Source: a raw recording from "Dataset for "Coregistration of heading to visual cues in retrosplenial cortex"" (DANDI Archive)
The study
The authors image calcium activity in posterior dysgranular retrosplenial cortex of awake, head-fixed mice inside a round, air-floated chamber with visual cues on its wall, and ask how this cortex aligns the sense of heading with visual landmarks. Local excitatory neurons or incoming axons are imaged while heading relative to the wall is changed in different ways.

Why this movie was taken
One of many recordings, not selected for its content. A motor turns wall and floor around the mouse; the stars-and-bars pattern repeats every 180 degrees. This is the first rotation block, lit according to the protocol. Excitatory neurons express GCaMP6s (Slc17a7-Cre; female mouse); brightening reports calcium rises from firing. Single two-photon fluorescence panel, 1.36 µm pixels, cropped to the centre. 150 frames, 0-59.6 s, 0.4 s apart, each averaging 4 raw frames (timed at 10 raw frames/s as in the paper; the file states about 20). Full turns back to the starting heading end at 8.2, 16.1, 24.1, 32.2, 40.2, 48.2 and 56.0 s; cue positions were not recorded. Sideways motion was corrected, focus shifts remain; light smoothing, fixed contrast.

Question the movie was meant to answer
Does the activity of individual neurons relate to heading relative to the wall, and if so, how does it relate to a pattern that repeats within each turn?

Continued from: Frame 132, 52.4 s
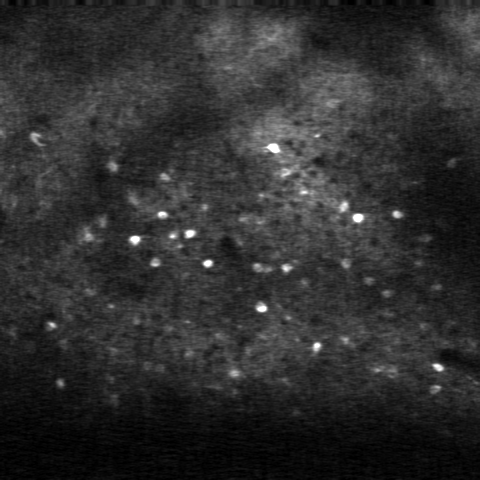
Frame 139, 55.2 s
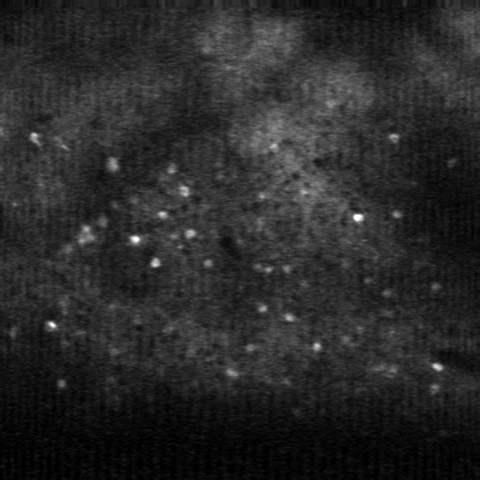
For about two seconds the cortex holds depth fairly well, and a few neurons follow their own time courses. Two adjacent left-hand cells fade progressively from 52.8 to 54.4 s while the brighter soma to their left holds. This pace suits GCaMP6s decay and modestly supports the firing suggested near 52.0 s for the one that was bright then. The other is the candidate from 49.6 s; it only fades through 53.5 s, so pattern tuning of it gains no support. A soma in the brighter neuropil strengthens from 53.2 s, stays bright through 54.4 s and begins to dim by 54.8 s, a plausible transient. A neighbour appears beside it by 54.4 s, however, and cells below the vessel-like gap emerge slowly, so some drift continues.

By 55.2 s a sharper depth shift probably takes over: the bright cell just below the upper neuron loses its core and many somata dim within 0.4 s, while an upper-right cell becomes clear. The neuropil falls too, and stronger interference may add to the dimming. The neuropil cell's abrupt loss is therefore not a clean decay. Pattern tuning would predict its return near 58 s; unique-heading tuning cannot be tested before the recording ends.

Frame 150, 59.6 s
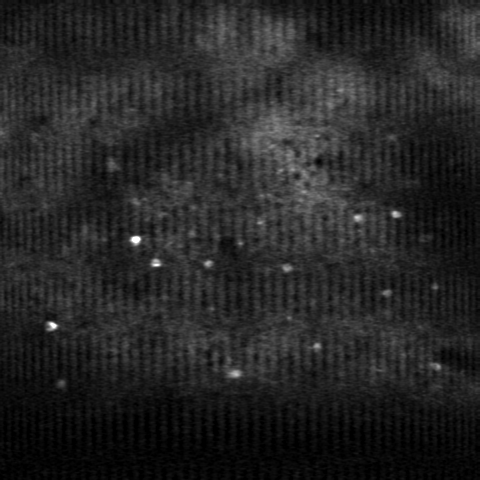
The cortex keeps moving in depth through the end of the last turn, leaving fewer neurons in the plane. From 55.2 to 56.8 s many left-hand somata fade nearly together. GCaMP6s decay could run at this pace, but the shared timing and sharpening dark holes favour drift. Cells above the left pair and beside the vessel-like gap emerge by 57.6 s and weaken by 59.6 s, as if the plane passed through them.

By 58.8 s the left pair, the far-lower-left soma and others regain brightness together, probably by refocusing. The lower-edge soma that peaked at 43.6 and 51.6 s brightens in the same step and dims by 59.6 s. A third response at the same heading was due near 59.6 s, so this one is about 0.8 s early and not separable from the shift. At the right, the long-bright soma stays dimmer as its neighbour strengthens.

The left-hand cells fade rather than return near 56 s, and the neuropil cell shows no clear return near 58 s, so pattern tuning gains no support. Across seven turns I can identify no neuron convincingly tuned to the pattern or a unique heading; focus shifts and interference could hide such tuning, so this does not show it is absent.

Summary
Excitatory neurons in retrosplenial cortex can combine visual landmarks with head-direction input, as known from other work. Here the wall and floor turn around a fixed head, so neurons must take heading changes from vision and perhaps stepping. GCaMP6s brightens when firing admits calcium, but a cell crossing the focal plane can look the same.

Only a sparse set of neurons is bright at any time. Some are bright for many seconds, including an upper-left cell from 0 to about 8 s and again from 22 to 42 s, from high expression or sustained firing. A few neurons follow their own time courses and probably fire: near 5, 22.0, 28.8 and 52-54 s.

Three times, from 6.0, 40.8 and 49.6 s, the diffuse neuropil brightens by about a fifth to a quarter within a second. The first two rises fade over 3-4 s; the third lasts about 5 s. Each begins about a frame before the dark holes change, so a broad calcium rise with movement or arousal is likely. Most turnover of single cells comes from the cortex shifting in depth, near 6.4, 8, 10.8, 13.6, 24.8, 41-42.4, 50 and 55.2 s, probably as the mouse moves. Dark holes and thin processes change along with the cells.

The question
This movie does not answer the question clearly; at most it gives weak negative evidence. Heading advanced almost steadily, about 45 degrees per second, yet no neuron convincingly fires once per turn, as unique-heading tuning predicts, or twice, as pattern tuning predicts. The two best transients, at 22.0 and 28.8 s, do not return a half or full turn later, and the upper-left cell stays bright through more than a full turn. The closest to a repeat is a lower-edge soma that peaks at 43.6-44.0 and 51.6-52.0 s, one turn apart, but not at the same heading near 35.6 s. Among the 100 most prominent cells, repetition at a fixed heading did not exceed chance, although an added tuned signal of 30% of a cell's peak would have been found in about two thirds (once per turn) or nine tenths (twice). The broad rises do not follow heading. Weak tuning, or tuning in cells that leave the plane, could still be present: depth shifts, interference and display saturation limit every test.

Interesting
1. The broad neuropil rises come with the depth shifts, at different headings. The likeliest cause is movement or arousal driving both, since other work couples such states to wide cortical excitation (PMC10238096); a change of depth could add to the brightening. I am fairly confident of the timing, less of the cause. Body video, pupil records and a calcium-independent label would test it.

2. The cortex seems to revisit similar depths. Neurons at 10.8 s largely overlap those at 42-45 s, and many return at 59.6 s; the first seconds are best matched near 20-22 s. The mouse may alternate postures. Matching frames to a depth stack would test this.

3. Neighbours in the brighter neuropil probably fire at different times: one fades by 29 s as another lights at 28.8 s. Local cells may carry separate signals beneath the shared rises. My confidence is low to moderate. Fast multi-plane imaging over many turns, with recorded cue position and motion-corrected traces, could test both this and heading tuning.

